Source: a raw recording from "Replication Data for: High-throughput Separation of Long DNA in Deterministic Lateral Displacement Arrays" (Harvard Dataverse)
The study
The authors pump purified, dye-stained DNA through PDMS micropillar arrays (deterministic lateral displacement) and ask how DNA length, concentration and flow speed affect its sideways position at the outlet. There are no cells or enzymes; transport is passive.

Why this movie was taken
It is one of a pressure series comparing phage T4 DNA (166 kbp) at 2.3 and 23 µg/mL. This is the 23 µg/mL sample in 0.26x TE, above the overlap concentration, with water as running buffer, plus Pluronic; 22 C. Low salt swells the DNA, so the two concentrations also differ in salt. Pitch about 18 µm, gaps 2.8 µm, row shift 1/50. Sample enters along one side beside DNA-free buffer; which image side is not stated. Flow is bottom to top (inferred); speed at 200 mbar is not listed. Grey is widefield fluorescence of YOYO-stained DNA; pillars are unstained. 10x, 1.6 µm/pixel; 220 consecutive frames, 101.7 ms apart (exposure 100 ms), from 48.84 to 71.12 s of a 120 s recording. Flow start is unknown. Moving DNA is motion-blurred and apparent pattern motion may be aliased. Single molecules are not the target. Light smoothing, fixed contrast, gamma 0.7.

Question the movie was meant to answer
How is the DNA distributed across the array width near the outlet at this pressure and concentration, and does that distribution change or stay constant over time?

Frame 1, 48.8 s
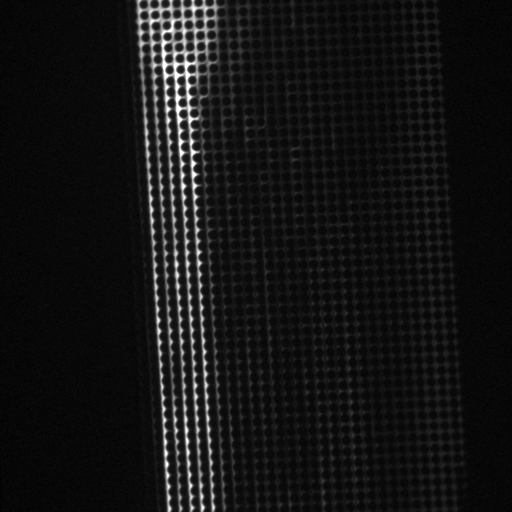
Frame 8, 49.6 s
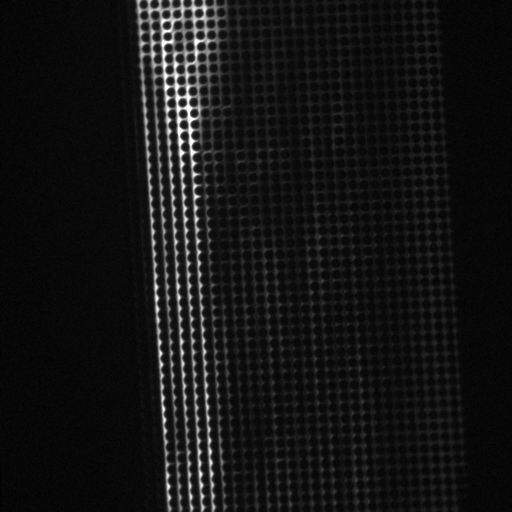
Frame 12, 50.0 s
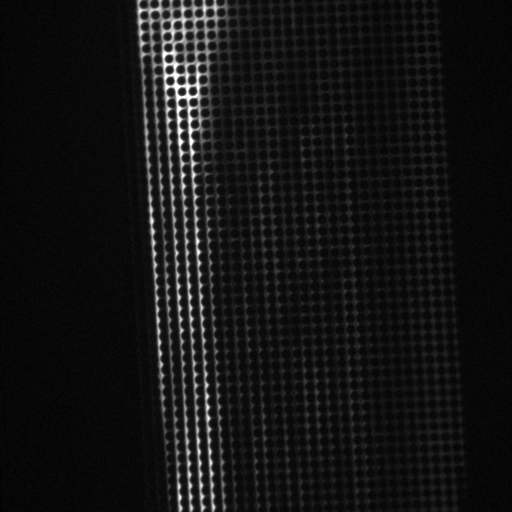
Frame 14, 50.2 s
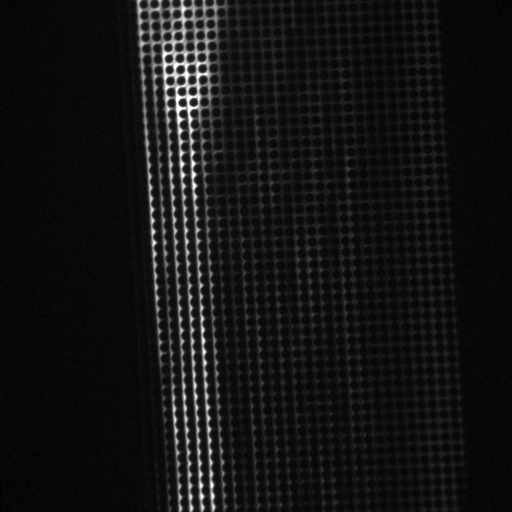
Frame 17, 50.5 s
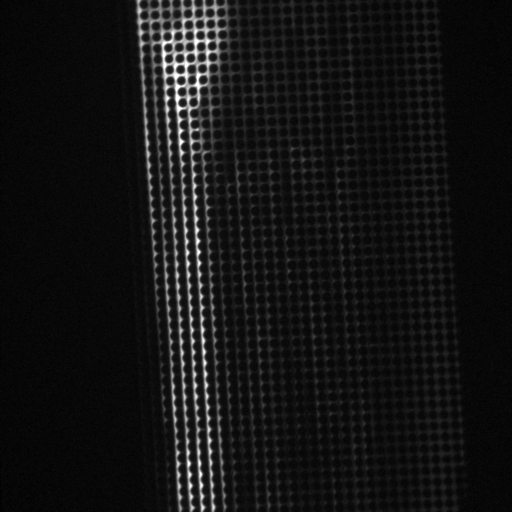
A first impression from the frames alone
DNA leaks out of the band mainly inward, the direction expected if it loses displacement and zigzags. Seen: fringes, stepped edges and crosswise threads repeatedly form on the inner flank. The edge-side boundary stays comparatively straight, and DNA does not clearly spread back into the emptied edge lane. Established: when pillar columns lean toward one side, undisplaced streamlines cross the columns toward the other side. Inference: part of the spread may be coils switching from bumping to zigzag where the flow changes, since random elastic mixing should leak both ways. Fringes cover one or two lanes, about 18 to 36 µm, within tenths of a second. That is much too fast for diffusion of T4-sized coils, so flow must carry the DNA. The wall may hide leakage on the edge side.

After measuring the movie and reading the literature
Crowded DNA band widens mainly away from edge
Near the outlet of a pillar sorting device a dense band of DNA shifts and widens away from the nearby edge, several times faster than it could if the pillars merely stopped pushing it sideways, so the flow itself must be diverted, for a reason these movies do not settle.

First, what could not be tested: velocity, DNA flux, the outlet's shape, and a mirror-image or unshifted array. The cause therefore stays inferred.

The device pushes long DNA sideways because its pillar columns lean slightly. Displaced DNA follows a column; undisplaced DNA crosses columns the other way, one lane per 50 rows. The first reader saw DNA leaving the band only on its inner side and suggested that some coils had stopped being displaced.

The asymmetry is real. I fitted the pillar lattice and measured DNA per lane and row. After the edge lane empties, the inner boundary moves inward by more than 0.4 lane in 184 of 197 frames over about ten rows; the edge-side boundary moves outward in 0 of 197. Mean shifts are 0.96 and 0.30 lane, both inward, so the band shifts as well as widens. Nearly DNA-free lanes remain on the edge side. It repeats at 100 mbar: 190 of 220 inward, 0 of 220 outward. It is mostly a standing flare. In frames 1-23 one contour measure does move outward near the top.

The proposed cause has the right direction but fails on speed. Zigzag allows 0.02 lane per row; the inner boundary moves 0.06, 0.12 and 0.18. Only the slow upstream drift fits partial zigzag. The flow must be diverted.

The 1000 mbar movie, with the band mid-array, partly meets the reader's refutation test. Spread goes outward in 118 and inward in 104 of 220 frames, but both at once in only 23: it mostly alternates. Against my reading, the mean outward shift vanishes with another baseline once dim DNA is cut, while the inward mean remains positive.

In the flare DNA per row rises about 2.6-fold and fills spaces between pillars. If flux is conserved, the stream slows and streamlines spread, mainly inward beside an edge. I favour this, at about 55%. Width does not track density over time, and outlet geometry or an obstruction remains open: the dilute movies show no clear inward flare, but injected flares show that readout is too weak to exclude a modest one.

The source paper reports viscoelastic instability of this stream, including a wave peak near the outlet, and calls 100 mbar stable. The nearest later paper, PMC10603618, states that flow inside DNA waves departs from the bulk direction. The kind of effect is known; the counted flank asymmetry and its rate against the zigzag ceiling were not found in the text I read.

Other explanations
(a) Outlet geometry or a local obstruction diverting all flow, about 30%. For: same rows in 3 of 3 high-concentration movies. The low-concentration comparison does not exclude it: a symmetric one-lane flare would move the readout by only 0.3-0.4 lane in the 500 mbar movie, within row-to-row scatter (0.39 and 1.26 lanes); a two-lane shift of half the DNA would move it about 1 lane; 2000 mbar shows -0.34 and -0.86 lane, i.e. if anything leftward. Signal per row also rises 1.3-1.6-fold there toward the outlet, which hints at something not specific to high concentration.
(b) Loss of displacement (zigzag) as main cause, about 10%. For: right direction; inward mean shift persists at 1000 mbar. Against: too fast; outward spread in many 1000 mbar frames. A minor share is allowed: upstream rows drift 0.005-0.013 lane/row, under the ceiling, at 100 and 200 mbar.
(c) Optical or threshold artefact, about 5%: rightmost DNA-poor lanes do not brighten toward the top; robust to cuts.
(d) Diffusion, <1% (established knowledge).

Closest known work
Nearest: PMC10603618 (opened, selected passages): local flow inside DNA waves in DLD differs from bulk flow and both increases and decreases separation quality; also cites lateral flow from array and boundary geometry. Same: diverted flow of dense DNA in pillars. Differs: triangular pillars. Left as new: only the counted one-sided widening beside a near edge, and its rate against the zigzag ceiling. PMC9611613 (opened): same data, instability reported, no flank asymmetry in the text read. PMC10893274 (opened, selected passages): DNA waves in quadratic and hexagonal arrays, strands fluctuating left or right of the array axis. PMC5827740 (opened, selected passages): viscoelastic fluid changes DLD critical size for beads. PMC11506467 (opened, selected passages): wall effects in DLD, no polymers.

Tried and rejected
NEEDED BUT NOT POSSIBLE: velocity or flux across lane boundaries (blurred, aliased); mirror-image or unshifted array; band far from the edge at 200 mbar; view of the outlet. Tried: half-maximum contours in frames 1-23 (outward in rows 5-1; threshold follows a changing peak, so unresolved). Temporal variance at low concentration: weak sensitivity by injected flares, and it does not recover the +0.02 lane/row expected of undisplaced DNA, so its null is not evidence of absence. Width versus density gain: no consistent correlation. My earlier statement that 1000 mbar flares both ways at once, more outward, was withdrawn after a check. Phase correlation returned whole-lane jumps in places, read as band changes rather than stage drift.

